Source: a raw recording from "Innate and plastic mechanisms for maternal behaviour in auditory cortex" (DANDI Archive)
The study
The authors image calcium in excitatory or inhibitory neurons of the auditory cortex of female mice while playing pure tones, recorded pup distress calls, and calls morphed to be faster or slower. They ask how much of the cortex's sensitivity to pup calls is innate, and how pup experience and oxytocin shape it.

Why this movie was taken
It belongs to a set from virgin females co-housed with a mother and litter and tested for pup retrieval every 12 h. During co-housing, slowed calls were played while oxytocin neurons were inhibited with halorhodopsin; imaging was 24 h after first retrieval. Here prototypical calls (most common inter-syllable interval) were played; the session name lists 71b, j6a and 61f. Sound times are not stored. In vivo two-photon imaging of synapsin-driven GCaMP6f in neurons; cells brighten as calcium rises with firing. One grey panel, about 3.9 frames/s, 0 to 59.14 s, an excerpt (raw frames 292-525 of 1220). Running mean of 3 frames (0.8 s), 0.6 px smoothing, fixed contrast, gamma 0.7, enlarged 1.5-fold; no motion or bleaching correction. Brief events are blurred in time; scale unknown; orientation may be rotated or mirrored.

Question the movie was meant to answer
Which neurons, if any, change calcium signal during the period when prototypical pup calls are played, and when?

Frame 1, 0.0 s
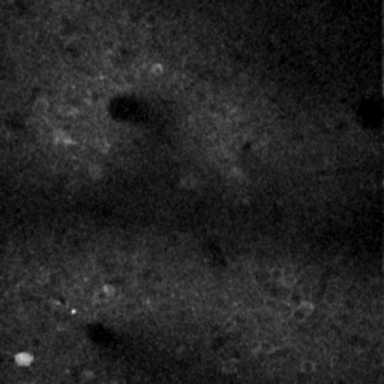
The auditory cortex is shown here as a thin optical slice through living tissue, probably layer 2/3, where neuronal cell bodies sit in a mesh of dendrites and axons. Synapsin drives GCaMP6f in neurons, so excitatory and inhibitory cells may both be labelled. When a neuron fires, calcium enters through voltage-gated channels, binds the sensor and raises its fluorescence, which outlasts the spikes by a fraction of a second or more. Thalamic and intracortical inputs carry sound to these cells, while local inhibition restricts which ones fire; the experiment asks which respond to prototypical pup calls after co-housing with oxytocin neurons inhibited.

At this moment most neurons show low calcium. Several somata appear as faint rings, because the sensor fills the cytoplasm and is largely kept out of the nucleus, and the neuropil gives a weak diffuse glow. Unlabelled blood vessels leave dark gaps, and the broad dim band is probably shadow from a vessel above. An irregular patch near the largest central vessel is somewhat brighter, possibly an active cell or overlapping processes. One uniformly filled soma is brightest, but a single frame cannot separate firing from sensor overexpression or poor health. Sound times are unknown, so this is a reference, not a proven silent baseline.

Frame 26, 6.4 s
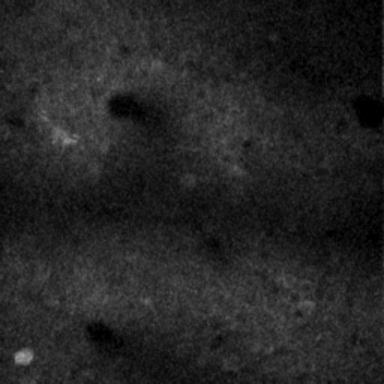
Several neurons lose signal early, probably as calcium is pumped out after spikes that began before this interval. The uniformly filled neuron falls most, to about half its starting level by 5 s, and the irregular patch drops by about a third. The ring-shaped soma beside the central vessel and a small cell near the lower vessel fade faster, within about 2 s. The fine dark cell profiles across the field keep their contrast apart from a brief movement near 3 s, so clearance explains these falls better than lost focus.

The neuropil then brightens weakly, by about 7% over much of the field near 3.5 s, and returns to its starting level by 6 s. That suggests a small shared wave of input, without a strong response in the two brightest cells. From 6.1 s the irregular patch brightens again with short branching processes, and the uniformly filled neuron begins to recover. The brain moves sideways slightly at the same moment and smears fine detail, so the exact onset of this activity is uncertain.

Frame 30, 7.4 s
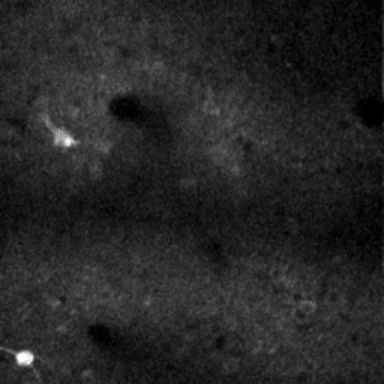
Two neurons brighten together over about a second, and the neuropil rises with them, so a shared drive is the likeliest reading. The irregular patch beside the central vessel resolves into a cell body with a thick process, probably a dendrite, so it is a neuron rather than only overlapping processes. Its short tapered end brightens first and then the soma fills, roughly doubling its signal. The uniformly filled neuron also gains signal steadily to more than twice its 6.4 s level, and by 7.2 s two thin neurites are visible leaving it.

Spikes invading the dendrites would raise calcium in soma and neurites alike, and frame averaging would stretch a fast onset into this ramp. The neuropil climbs to about 7 to 8% above its usual level over most of the field; in visual cortex such signals pool many axons and dendrites and are coherent over at least 200 µm (PMC5519560). The brain is still moving, which blurs small profiles, so fine detail is unreliable here. A call, or activity tied to the movement itself, could supply the drive.

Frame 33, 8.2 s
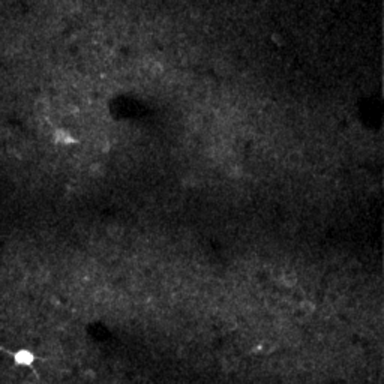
The shared rise reaches its peak across the neuropil near 8 s, about 9% above its usual level, while the two bright neurons part ways. The neuron with the thick dendrite loses about a quarter of its somatic signal over 0.8 s, its process fading to a thin trace, while the uniformly filled neuron stays very bright and shows a further short neurite. GCaMP6f can lose signal this quickly as calcium is pumped out after spiking. Different numbers of spikes or different calcium buffering could make two cells with the same drive decay differently, so their separation does not rule out a shared event.

Movement has largely settled by 8.2 s, when fine dark profiles regain their usual contrast, so falling calcium is a better explanation for the dimming dendrite than a lasting change of depth. A compact spot toward the lower edge, new at 8.2 s, is probably an active bouton or dendritic segment joining the event. Without sound times, it cannot be called a response to a pup call.

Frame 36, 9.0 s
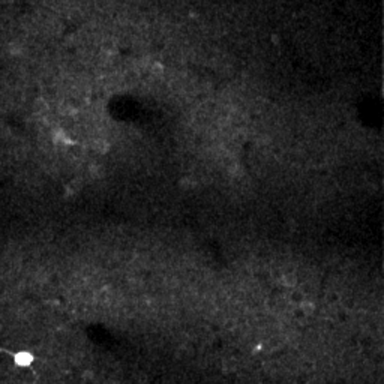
The shared event is ending, and calcium is being cleared at different speeds in different parts of the tissue. The neuropil falls back to near its usual level by 9.0 s. The neuron with the thick dendrite keeps dimming and its thin trace is lost by about 8.4 to 8.7 s, while the uniformly filled neuron's shorter neurites fade before its soma, which stays clipped. Thin neurites have a high surface-to-volume ratio and usually clear calcium faster than a soma. Fine profiles elsewhere keep their contrast, so a moving focal plane is not needed to explain this order.

Two local signals come late. The compact spot toward the lower edge peaks near 8.7 s at about four times its resting brightness, as expected for a brief transient in a bouton or dendrite. A soma at the edge of the shadowed band brightens through 9.0 s. The soma above the central vessel also brightens on one side near 8.4 s, a weaker candidate for activity.

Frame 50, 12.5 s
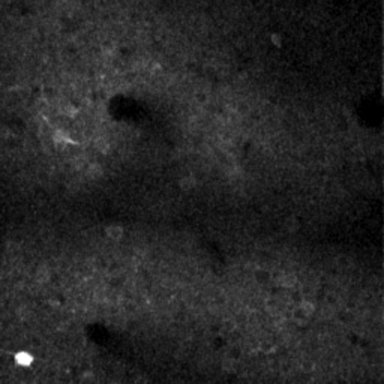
Calcium falls and then rises again in both bright neurons, and by 12.5 s a second shared event has begun. The neuron with the thick dendrite has a small rebound at 9.7 s, when it is a compact bright soma with almost no process, then fades over nearly 2 s, a plausible pace for calcium clearance. By 12.5 s it is rising again, together with its short tapered process and a second thin process on the opposite side.

Other elements rise at the same moment: the uniformly filled neuron recovers from a dip near 11.8 s and its soma is widely clipped, a ring-shaped soma appears in the shadowed band, and the neuropil is about 8% above its usual level. Fine dark profiles keep the same contrast throughout, so shared input explains this better than a change of depth. The compact spot is nearly gone by 9.5 s, so it lasted only about a second, as a local calcium transient would. Whether the new event follows a call cannot be told.

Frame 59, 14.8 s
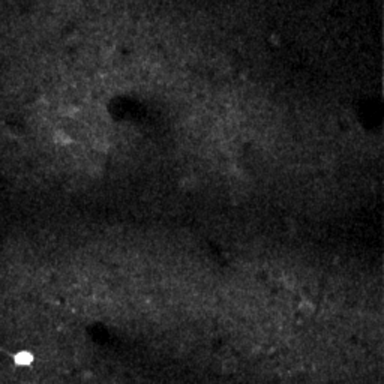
The second shared event peaks near 13 s and then subsides. The neuron with the thick dendrite, the uniformly filled neuron with its neurites, the oval soma and the ring-shaped soma in the shadowed band all reach a maximum between about 12.8 and 13.3 s, as the neuropil peaks at 8 to 10% above its usual level. The rise is strongest around the thick-dendrite neuron but extends over most of the field. This fits common synaptic drive to many axons, dendrites and a few cell bodies.

The thick-dendrite neuron then loses signal over about 2 s, its processes shortening before the soma is left as a dim patch by 14.8 s. The shadowed-band soma and the neuropil decline with it, while the uniformly filled neuron stays clipped but loses its neurites. A small spot beside the dark gap further out peaks at 13.3 s and fades over about a second, probably a local transient in a dendrite or axon. Fine profiles hold their contrast, so these losses look like calcium clearance rather than a slipping focal plane.

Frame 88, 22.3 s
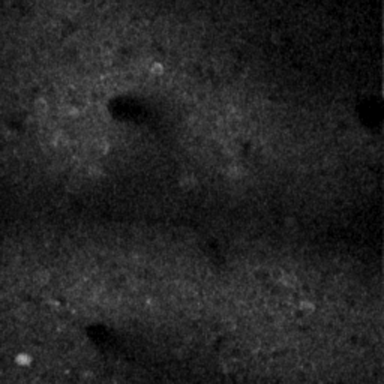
The uniformly filled neuron finally clears its calcium: its soma falls from clipped at 14.8 s to about a third of that signal by 22.3 s, and its neurites vanish. GCaMP6f usually decays within about a second after brief firing, so a decline lasting seconds probably reflects tapering spikes or slow clearance. Overexpression alone does not explain its brightness.

A separate event interrupts this at 18 to 19 s. Neuropil on the far side of the thick-dendrite neuron from the shadowed band brightens by about 12%, but most of the field does not. Points at several separate sites, some near the lower vessel, flare and fade within 1 to 2 s, and the uniformly filled neuron rebounds slightly. The points are probably active boutons or dendritic segments, so this looks like input reaching part of the tissue. The thick-dendrite neuron does not join and sinks toward the neuropil by 20 s.

The small ring-shaped soma above the central vessel returns at 21.0 s and strengthens by 22.3 s, probably from new firing, since fine detail elsewhere is unchanged.

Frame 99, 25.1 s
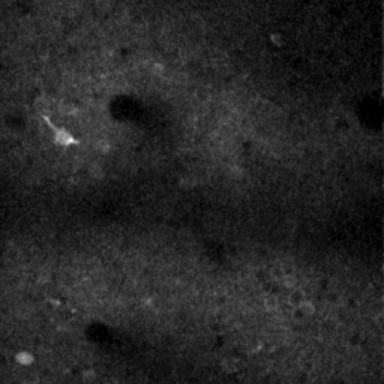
The neuron with the thick dendrite fires as a third field-wide event begins. It is barely distinguishable from the neuropil until about 24.6 s, yet by 25.1 s its soma has more than doubled and its tapered dendrite and a short process on the opposite side are bright. A burst of spikes invading the dendrites would load the whole cell with calcium this fast, and frame averaging means the true onset was probably faster. The short process lights up with the soma and joins it, so it probably belongs to this neuron.

The neuropil climbs at the same time, to about 10% above its usual level at 25.1 s, so many axons and dendrites are active with it. A cell near the far upper edge begins to brighten slightly earlier, from about 23.8 s. A brief movement of the brain near 24 s precedes the event, so movement or arousal could supply the drive as well as sound. The small ring above the central vessel peaks near 22.8 s and fades, while the uniformly filled neuron remains moderate.

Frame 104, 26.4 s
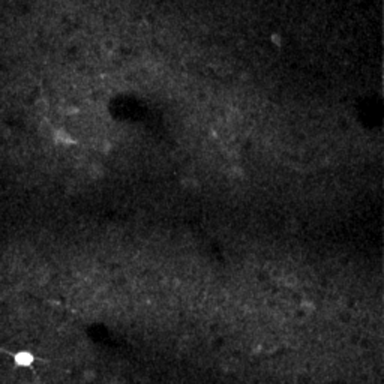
The uniformly filled neuron now fires in what is probably a strong burst, just after the neuropil peaks. Its soma, moderate at 25.3 s, climbs to clipping by 25.9 to 26.1 s and stays there, with neurites on several sides as calcium loads the whole cell. The vessels change only slightly, so focus is unlikely to explain this step.

The neuropil peaks at about 11 to 13% above its usual level at 25.3 to 25.6 s, across most of the field, and is back to it by 26.4 s. The neuron with the thick dendrite peaks near 25.3 s and then dims in soma and dendrite over about a second, as GCaMP6f would after spiking stops. The two neurons thus peak in sequence around one shared wave of activity.

Two small spots, one beyond the central vessel and one toward the lower edge, rise by 25.3 s, peak near 25.6 to 25.9 s and largely fade by 26.4 s. They are probably dendritic or axonal transients in the same event. A common drive is likely, but a call is only one possible source.

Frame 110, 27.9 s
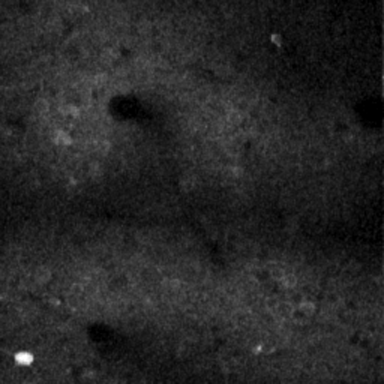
The burst in the uniformly filled neuron is winding down while a new wave of activity builds in the neuropil around it. Its soma stays clipped to about 27.1 s, then dims at the edges by 27.9 s, and its neurites shrink to a faint trace. Thin neurites usually clear calcium faster than the soma, which fits this order, although clipping hides when the somatic fall began. The neuron with the thick dendrite keeps fading, more slowly than before.

From about 27.4 s the neuropil brightens nearly everywhere, reaching about 11% above its usual level by 27.9 s. Neither main neuron rises with it, so the wave is not light spilling from them, and shared input need not make these two cells fire.

A pair of adjacent points above the central vessel brightens from 26.6 s, peaks near 27.1 s and is much weaker by 27.9 s, probably boutons or a short dendritic stretch with a local transient. The spot toward the lower edge returns at 27.9 s as the neuropil rises. The source of this second wave, about 2.5 s after the last, is unknown.

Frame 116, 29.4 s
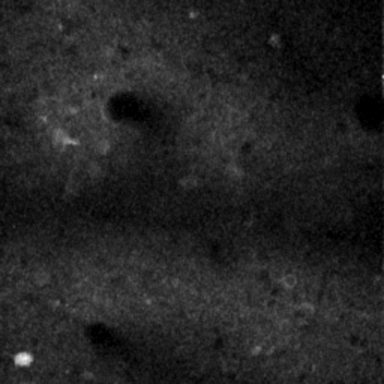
The field-wide wave of activity reaches a plateau near 28.4 s, about 12% above the neuropil's usual level, and is over by 29.4 s. The uniformly filled neuron keeps clearing calcium through it: its soma falls out of clipping and is moderate by about 28.9 s, with only a stub of neurite left. The neuron with the thick dendrite also sinks to its lowest near 29.2 s. Many axons and dendrites are thus active while the two brightest cells are not.

The spot toward the lower edge gives the clearest local event. It peaks near 28.7 s, joined by a second point and a thin strand between them, and fades by 29.4 s. Points elsewhere, some near the far upper edge, flare at about 28.9 s. Their timing with the neuropil suggests active boutons or dendritic segments sharing an input.

The central vessel widens slightly as the wave ends, possibly a small dilation following activity. At 29.4 s the thick-dendrite neuron's short process doubles abruptly and its soma starts to rise, probably the start of new firing.

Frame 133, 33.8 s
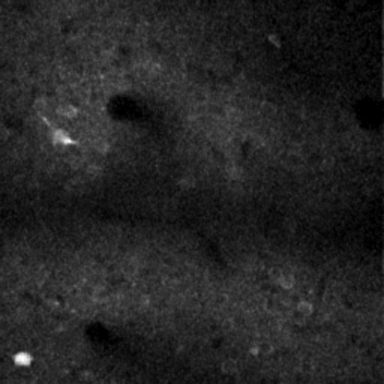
The uniformly filled neuron fires again, probably in a new burst about 4 s after the last. Its soma goes from below clipping at 29.4 s to clipped by 30.0 to 30.2 s, and its neurites light up. They persist at 31.0 s and are largely lost by 31.7 to 32.0 s, while the soma shrinks more slowly and drops below most of its clipping by 33.8 s, the same neurites-first clearance as before.

The neuron with the thick dendrite brightens slightly earlier, peaking near 30.0 s in its soma and both processes. It dips at about 31.0 s, then builds again to about 33.0 s and remains bright, so its calcium is probably being topped up by repeated spikes.

This near-coincidence happens without a shared wave: the neuropil is slightly below its usual level at 30.2 s and gains only about 5% near 33.3 s. The two cells may share a private input, or overlap by chance. Beyond the central vessel, a small spot peaks near 32.8 s and is gone by 33.8 s, perhaps a local dendritic or axonal transient. Call timing is unknown.

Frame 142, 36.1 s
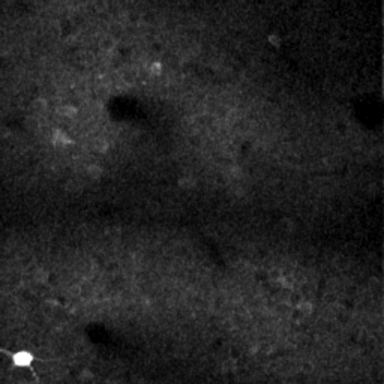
The uniformly filled neuron fires another probable burst. Its soma keeps dimming to about 34.6 s, then is clipped by 35.8 s with neurites lit on several sides, and these are clearer still at 36.1 s. Calcium entry along the whole cell explains this better than focus, because the vessels barely change. Its bursts near 25.9, 30.2 and 35.8 s, like the earlier pair near 8 and 13 s, are about 4 to 6 s apart, from either repeated sounds or spontaneous activity.

The neuron with the thick dendrite does the opposite: its thin process goes first, by about 34.8 s, and its soma loses nearly half its signal over 2 s, probably as spiking stops and calcium is cleared. This mismatch argues against a common drive for this burst, and the neuropil agrees, staying 2 to 3% below its usual level.

The small ring-shaped soma above the central vessel brightens, most along one edge, from about 35 s and is bright at 36.1 s. Its rise overlaps the filled neuron's burst, but it probably reflects its own brief firing.

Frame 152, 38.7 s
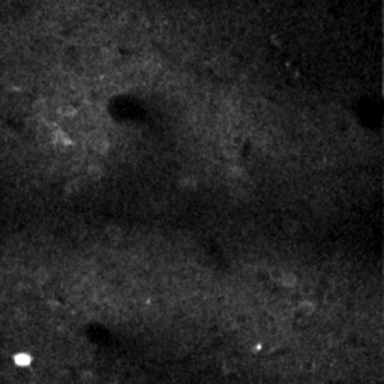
The uniformly filled neuron finishes loading and then clears calcium after its latest burst. Its neurites brighten to a peak near 36.6 s, weaken from 37.4 s and are largely gone by 38.7 s, while the soma remains clipped but narrows, repeating the neurites-first order.

The small ring above the central vessel dims to a fainter ring by about 37 s and fades into the neuropil by 38.7 s, a pace that fits calcium clearance after a small event.

A more local wave of activity then arrives. Neuropil on the far side of the thick-dendrite neuron from the shadowed band rises about 10% by 38.7 s, with only 2 to 3% elsewhere. The compact spot toward the lower edge emerges at 38.1 s and is intense by 38.7 s, at the same place as near 8.7, 25.6 and 28.7 s, and points near the far upper edge flare with it. Each time the neuropil was raised too. Recurrent input to these boutons or dendritic segments is therefore likelier than the same depth returning, since fine profiles keep their contrast. The thick-dendrite neuron regains its thin process only slightly.

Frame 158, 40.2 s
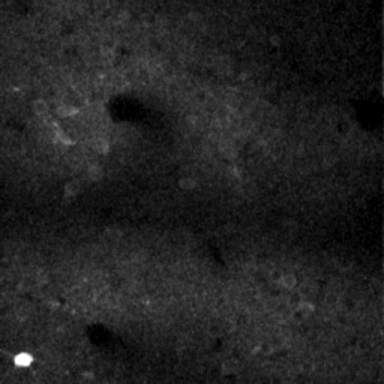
The local wave of activity ends and the neuropil sinks below its usual level, by about 7% at 40.2 s, with the shadowed band darkest of all. The central vessel is at its widest near 39.4 s, so a small dilation following the activity could deepen the shadow cast by vessels above. Fine dark profiles keep their contrast, so the slice itself has probably not moved far.

The compact spot toward the lower edge is strong to 38.9 s and nearly gone by about 39.4 to 39.7 s, leaving a faint strand, as thin processes clear calcium quickly. A soma at the edge of the shadowed band, which also lit up near 9 s, brightens to a peak near 39.4 s and is still visible at 40.2 s, a delayed response of one cell to the same kind of event. The neuron with the thick dendrite loses somatic signal, so that its processes stand out as a narrow streak.

The uniformly filled neuron dips near 39.4 s, then brightens again and regains a thin neurite by 40.2 s, probably the start of a modest burst.

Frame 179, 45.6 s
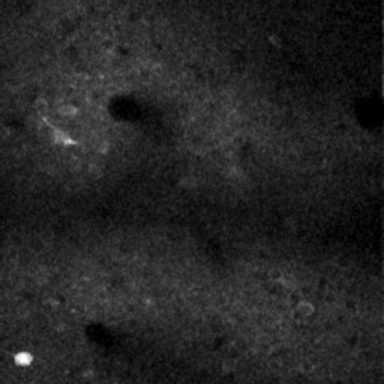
The small ring above the central vessel now gives its clearest calcium transient. It is lost in the neuropil at 40.2 s, forms a bright ring by 41.0 s, peaks near 41.2 to 41.5 s at about twice that level and fades over the next 2 s. A fast rise and slow decay while the vessel outline barely changes suggests a brief burst followed by calcium clearance.

The uniformly filled neuron has faint neurites on both sides to about 41.0 s, so the single neurite at 40.2 s probably did mark a modest burst. It dims to its lowest near 43.5 to 43.8 s, then rises again to 44.5 s with a faint neurite, probably another burst.

The thick-dendrite neuron brightens in soma and dendrite by 42.0 s, declines, then brightens again from 45.6 s. Each rise begins roughly 1.5 to 2 s after a burst of the filled neuron. Earlier the order differed, so a causal link is only a guess. The neuropil shows no shared rise with the first pair, but it gains about 6% as the thick-dendrite neuron starts up at 45.6 s.

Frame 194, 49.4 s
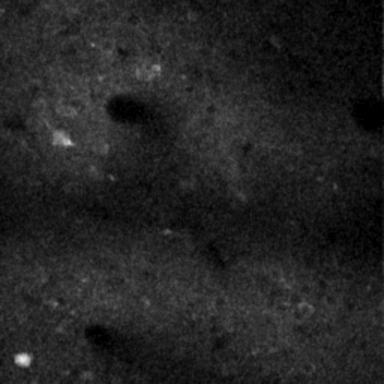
The thick-dendrite neuron fires its strongest event so far, peaking in soma and both processes near 46.1 to 46.3 s. It then clears calcium over about 2 s, its dendrite fading before its soma. The uniformly filled neuron regains neurites by 46.3 to 47.1 s as its soma clips again, probably another burst only 2 to 3 s after the last, so a 4 to 6 s rhythm does not hold. The neuropil gains about 6% at the start of this, over part of the field.

Two neurons sitting side by side above the central vessel now separate, and the larger one probably fires. The smaller ring is clear by 47.6 s. The larger ring emerges from the neuropil at 48.4 to 48.6 s and about doubles in signal by 48.9 s, while the vessel and oval soma hardly change. Neuropil on that side of the field, around and beyond the thick-dendrite neuron, rises about 8% with it, so this cell may share a local wave of input.

By 49.4 s scattered points appear near the shadowed band as a brief movement begins, so some may be processes crossing focus.

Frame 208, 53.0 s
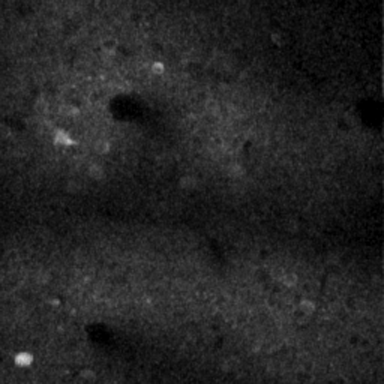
The neuron with the thick dendrite probably fires another burst. Its soma and both processes brighten from 49.4 s to a peak near 50.7 to 50.9 s. The soma then stays within about 15% of that peak to 52.5 s, longer than one brief GCaMP6f transient usually lasts, so further spikes probably topped up its calcium; a second small rise of the long dendrite near 52 s supports this. By 53.0 s the soma has dimmed and the long dendrite is nearly lost, the same dendrite-first order as before. Brief movements near 49.7 and 52.5 s blur fine profiles and may add to the loss.

Of the side-by-side pair, the larger neuron fades into the neuropil by about 51 s, which fits clearance after a brief event. The smaller one strengthens to about 52.7 s and is a sharp ring at 53.0 s, confirming that they are separate cells. The uniformly filled neuron falls to a low near 51.2 s, then recovers part of its signal by 53.0 s without clear neurites. The neuropil is slightly below its usual level at 50.7 s, so this burst has no shared wave behind it.

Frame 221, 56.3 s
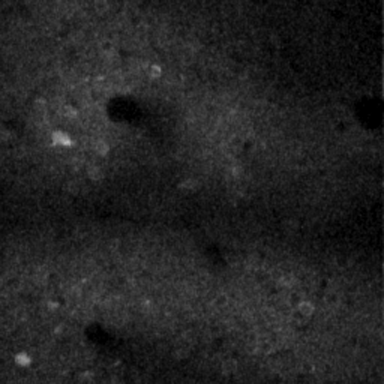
The neuron with the thick dendrite probably fires again, about 4 s after its last peak. It keeps clearing calcium until 54.0 s, then by 54.8 to 55.0 s its soma, long process and short tapered process are all bright together, as expected when spikes invade the dendrites. The long process fades by 55.8 s and is lost by 56.3 s, while the soma dims more slowly, repeating the dendrite-first order.

The uniformly filled neuron joins only weakly. Already well below clipping, it falls from a small peak at 53.3 s to 54.3 s, gains about a quarter at 55.0 s as the other cell peaks, then drops by more than a third by 56.3 s. It shows no neurites, so this is at most a few spikes on top of calcium clearance.

Separate small spots flash near the lower vessel at 53.5 to 54.0 s, and at about 55.3 s both beyond that vessel and above the central one, each largely gone within 1 to 1.5 s. They are probably brief dendritic or axonal transients. The neuropil shows no shared rise with this burst.

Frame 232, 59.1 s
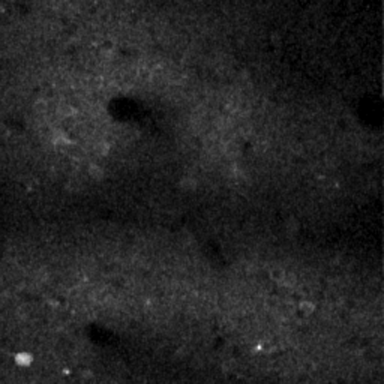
The neuron with the thick dendrite ends the excerpt clearing calcium from its last probable burst: its soma dims steadily over nearly 3 s to a faint patch with a short tapered process. The vessels barely change, so clearance explains this better than focus. The smaller ring-shaped neuron above the central vessel stays clear to about 57.9 s, then sinks into the neuropil by 59.1 s, probably from falling calcium.

The uniformly filled neuron brightens modestly near 57.3 s, dips, and is brighter again at 59.1 s with a hint of a neurite, possibly the start of another burst. Several small spots light up only at the end. The strongest, toward the lower edge, is at the place that flared near 8.7, 25.6, 28.7 and 38.7 s, so the same bouton or dendritic segment is probably active again.

Over the minute a few neurons fired, sometimes with field-wide neuropil waves, near 8, 13, 25.5 and 28 s, and sometimes without. Such waves show that much of the tissue received input together, but without sound times no cell can be called pup-call responsive.

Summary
Auditory cortical neurons admit calcium when they spike, and GCaMP6f reports this as brightening that fades as calcium is cleared. Over this minute most cell bodies stayed dim, a few changed strongly, and the neuropil brightened repeatedly across much of the field.

The uniformly filled neuron lost about half its signal in the first 5 s, then probably burst near 8, 13, 25.9, 30.2, 36, 40.2, 44.5 and 47 s. Its neurites lit in these episodes, and it declined to moderate by 56.3 s. The neuron with the thick dendrite probably fired near 7.4, 13, 25.1, 30 to 33, 42, 46, 50.7 and 55 s, its long process usually fading before its soma. Two adjacent neurons above the central vessel gave smaller events, the smaller one clearest near 41 s and the larger one near 48.6 s.

The neuropil rose by about 8 to 12% over most of the field near 8, 13, 25.5 and 28 s, more weakly near 3.5 s, and in only part of it near 18.4, 38.7 and 49 s. Both main neurons joined the waves at 8, 13 and 25.5 s but fell during the one at 28 s. The brain moved briefly, chiefly near 6 to 7, 24 and 49.5 s; otherwise fine profiles kept steady contrast, so large changes of depth do not explain most events, though shifts of a fraction of a cell's thickness cannot be excluded.

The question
The movie answers this partly: it shows which neurons probably changed calcium and when, but not whether calls caused it. The best candidates for shared input are the uniformly filled neuron (6.4 to 8 s; about 12 to 13.3 s; 25.3 to 26.1 s) and the thick-dendrite neuron (6.4 to 7.4 s; 11.8 to 13.1 s; 24.6 to 25.3 s), because they rose with the neuropil. Their other bursts, such as the filled neuron's at 35.8 s and the thick-dendrite neuron's at 50.7 s, came without such a wave. Vessel interiors stayed dark, and the main cells fell during the 28 s wave, so the neuropil rises are not changes in illumination or light scattered from those cells. Brain movement preceded the waves at 8 and 25.5 s, so arousal could drive them instead of sound. Without sound times or a silent baseline, evoked and spontaneous activity cannot be separated.

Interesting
1. Several neuropil waves and bursts of small spots fell about 10 s apart, near 8.5, 18.5, 28.5, 38.7, 49 and 59 s, with others between, and the 25.5 s wave does not fit. This could mark repeated sounds, a slow network rhythm or slow vessel oscillation. The spacing was not consistent in other recordings of the set, so my confidence is low. Aligning the full recording to stimulus times would test it.

2. In both main neurons, thin processes usually lost signal before the soma. Faster calcium clearance in small volumes would explain it, but somatic clipping or slight defocus could mimic it. My confidence is moderate. Fast volumetric imaging with a calcium-insensitive red fill would separate these.

3. A spot toward the lower edge flared near 8.7, 25.6, 28.7, 38.7 and 59.1 s, at the same place and for about a second in each completed event. The neuropil was raised in the four complete cases, so it is probably a bouton or dendritic segment sharing that input. My confidence is moderate. Motion-corrected imaging aligned to sound onset, with a structural marker, would test it.

4. The uniformly filled neuron was visible throughout yet fluctuated repeatedly. It could be a very active cell, possibly an interneuron, or an overexpressing cell with sensor in its nucleus. I am fairly confident of the fluctuations, but not of the cell type. Targeted patch recording and later staining for nuclear sensor and interneuron markers would test this.

